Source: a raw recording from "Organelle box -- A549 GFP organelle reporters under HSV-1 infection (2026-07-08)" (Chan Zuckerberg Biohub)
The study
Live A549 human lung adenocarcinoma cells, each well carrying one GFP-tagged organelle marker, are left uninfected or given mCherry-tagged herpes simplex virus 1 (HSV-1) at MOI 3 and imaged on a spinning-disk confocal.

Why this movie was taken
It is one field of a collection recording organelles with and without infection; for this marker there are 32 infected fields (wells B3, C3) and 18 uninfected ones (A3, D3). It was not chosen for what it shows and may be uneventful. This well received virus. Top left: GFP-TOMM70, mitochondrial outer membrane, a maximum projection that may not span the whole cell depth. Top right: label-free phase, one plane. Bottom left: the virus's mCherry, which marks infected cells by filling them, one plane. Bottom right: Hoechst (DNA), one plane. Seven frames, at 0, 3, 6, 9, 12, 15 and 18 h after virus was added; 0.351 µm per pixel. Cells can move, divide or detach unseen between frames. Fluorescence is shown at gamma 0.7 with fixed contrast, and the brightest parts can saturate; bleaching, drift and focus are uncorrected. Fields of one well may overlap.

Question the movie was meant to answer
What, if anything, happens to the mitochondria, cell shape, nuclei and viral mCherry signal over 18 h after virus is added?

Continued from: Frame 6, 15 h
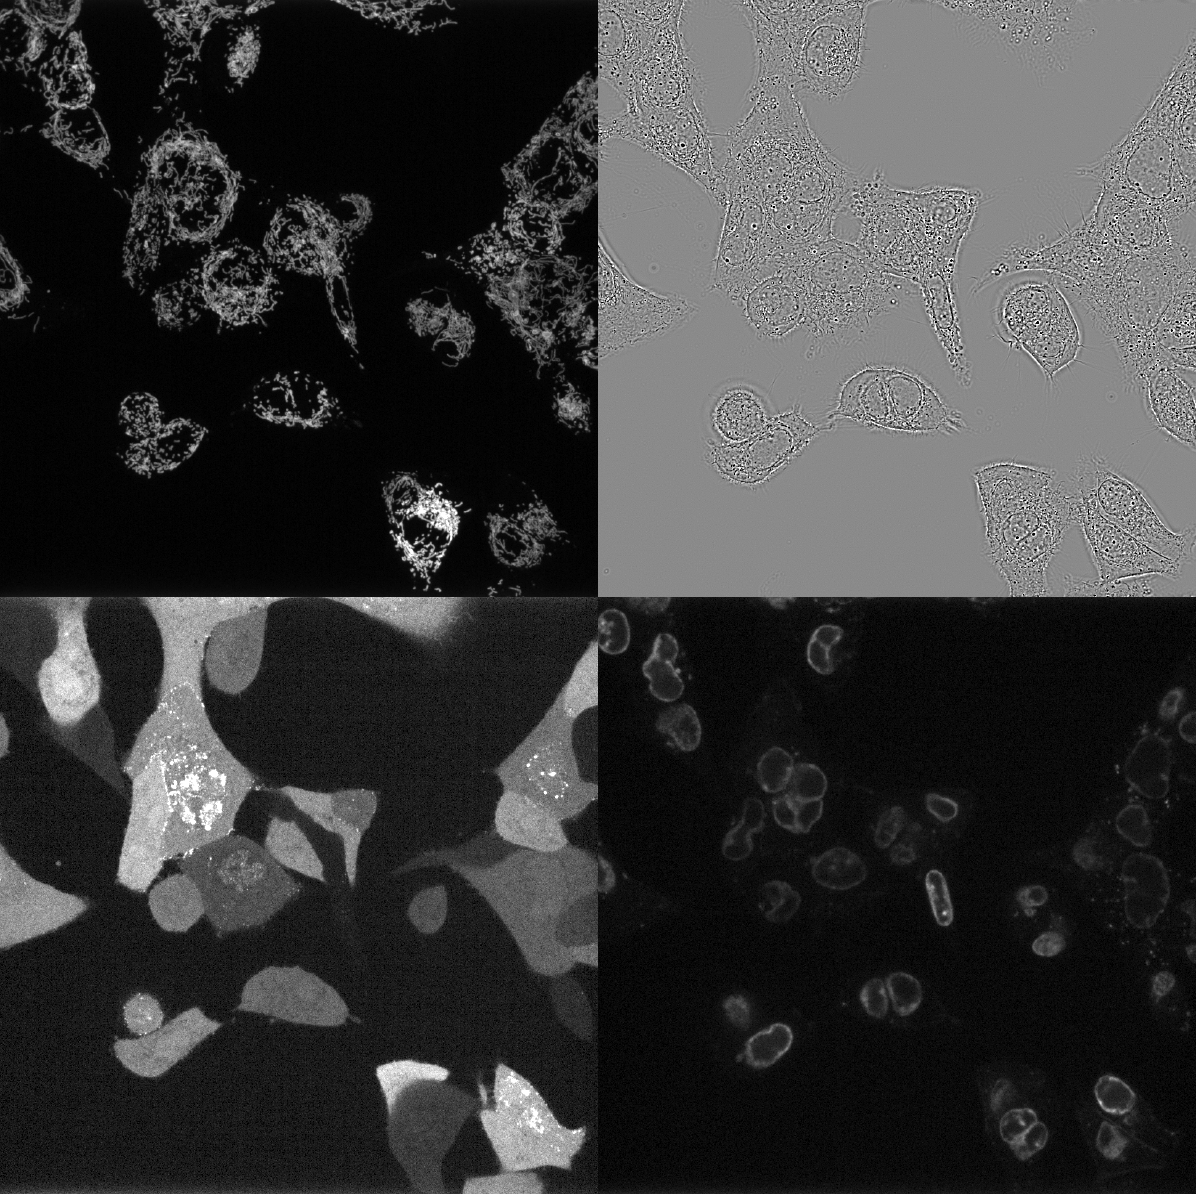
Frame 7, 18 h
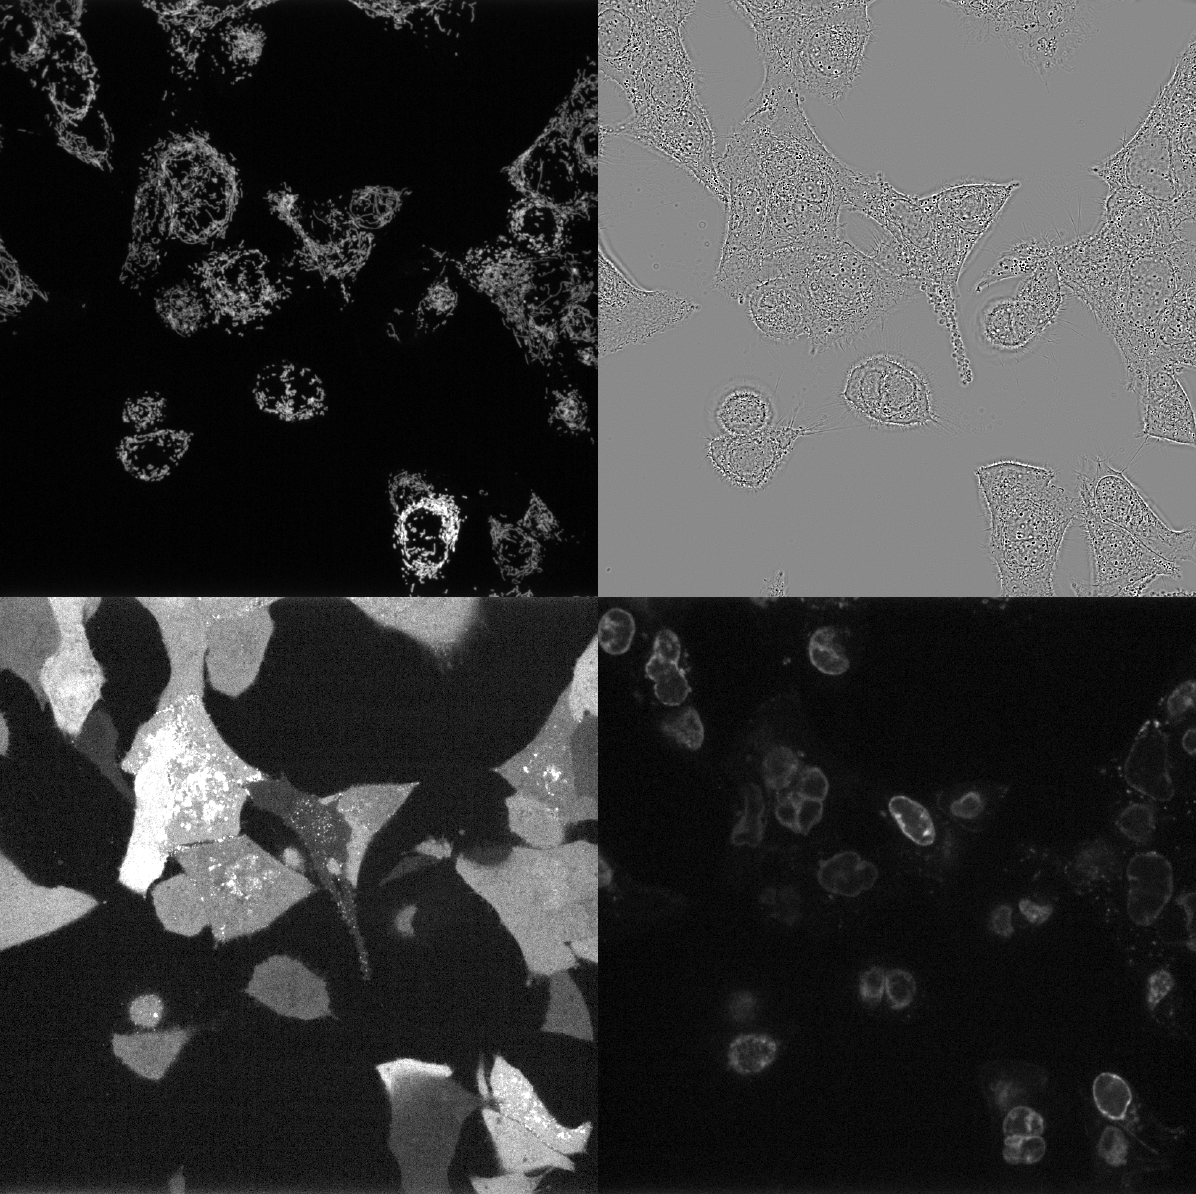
Late infection is now reorganising whole cells, and the spindle cell bears out the 15 h suggestion that nuclear remodelling precedes strong reporter expression. Its mCherry is now clear, with puncta, and fills the band that crossed the central pair as well as the trailing process. Its rimmed nucleus has advanced about 29 µm into that leading part, and mitochondria form a streak beside it, leaving most of the trailing process without them. Nucleus and organelles probably moved together along microtubules as the cell migrated, although overlap with the central pair makes some mitochondria hard to assign.

The cell below the clustered nuclei and its round neighbour now share one mCherry level without a visible border, but their mitochondria stay in separate clusters. Independent brightening is as likely as fusion: the strongly positive pair near the brightest TOMM70 cell lost its visible border the same way at 15 h, yet shows a sharp dividing line now. The strap-like cell has brightened to saturation and keeps its border.

Adhesion keeps failing: the binucleate cell has rounded further on retraction fibres, with stubby mitochondria around its nuclei; its slightly lower mCherry may be a focus effect. The brightest TOMM70 cell has gathered its mitochondria into a perinuclear ring. The overlapping round cell and its neighbour have separated into a rounded and a narrow cell, supporting overlap. Most infected cells still hold mCherry, so widespread lysis has not begun.

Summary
HSV-1 delivers its genome to the nucleus, and its gene expression, genome replication and cytoskeletal effects are known to remodel the host cell. At 0 h, mCherry was at background and these A549 cells held mixed, mostly tubular mitochondria. By 3 h many networks had elongated, before any detectable reporter. Faint mCherry appeared in about six cells by 6 h, spread and brightened unevenly at 9 h, when puncta also appeared, and filled most cells by 12–18 h. Chromatin-rimmed nuclei appeared from 6 h and became common by 15 h, probably as replication compartments pushed host DNA outward. Mitochondria fragmented later and less uniformly: the binucleate cell kept long tubules at 9 h, then broke them into short pieces gathered around its nuclei by 12–18 h, while the spindle cell still had filaments at 15 h. The binucleate cell also shrank from about 980 to 470 µm² between 12 and 18 h, rounding on retraction fibres, although other cells stayed spread or recovered from earlier rounding. Divisions were inferred only up to 6 h, and the number of nuclei in view did not grow. Widespread lysis was not seen, since most positive cells still held mCherry at 18 h.

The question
The movie, compared with three uninfected and two other infected fields, answers much of it. Viral mCherry clearly rises, from background at 0–3 h, through about a quarter of nuclei lying in positive cells at 6 h, to most by 12 h and nearly all by 15–18 h; the uninfected fields stay dark. Nuclei shift from mostly uniform chromatin (0 h) to bright rims around darker interiors (15–18 h), sometimes with swelling; the uninfected field whose nuclei were inspected keeps uniform chromatin. Mitochondria change in two steps, elongating by 3 h and fragmenting from 9 to 18 h, with the share of network length in short pieces roughly doubling here from 3 to 18 h. Infected fields share both steps and uninfected ones do not, so they are probably linked to infection, although the early step could reflect the inoculum. Published work reports both elongation (PMC9262197) and fragmentation (PMC6132932, PMC8609356) in HSV-1 infection. TOMM70 dimming along each mitochondrion also occurs without virus and should not be read as an effect. Shape changes are mixed, and early rounding also occurred in mCherry-dark cells. Uninfected fields gained nuclei over 18 h while infected ones did not, which fits halted proliferation or cell loss. The 3 h gaps, out-of-plane nuclei, few wells and TOMM70's silence on mitochondrial function limit the answer.

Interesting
1. The spindle cell's nucleus gained a chromatin rim by 15 h, while mCherry was barely detectable, then moved about 29 µm by 18 h along an extension crossing the central pair. Replication may precede strong reporter expression, and microtubule motors may move nucleus and mitochondria in a migrating cell. Confidence: moderate for order, low for mechanism. Test: label ICP8, image every 10 minutes, and inhibit dynein or depolymerise microtubules.

2. The cell below the clustered nuclei and its round neighbour had different mCherry levels at 15 h but one level without a visible border at 18 h. This could be glycoprotein-driven fusion, but their mitochondria stayed apart, and another pair lost its visible border at 15 h only to show a dividing line at 18 h. Confidence: low. Test: mix differently labelled cells, use a membrane dye, and infect with gB-null virus complemented for entry.

3. Reporter puncta around the clustered nuclei grew into large masses from 9 to 15 h, and others lined cell contacts. They could be virion-loaded secretory membranes, endosomes or mCherry aggregates. Confidence: high for accumulation, low for identity. Test: stain capsid, gD, TGN46 and LAMP1, with correlative electron microscopy.

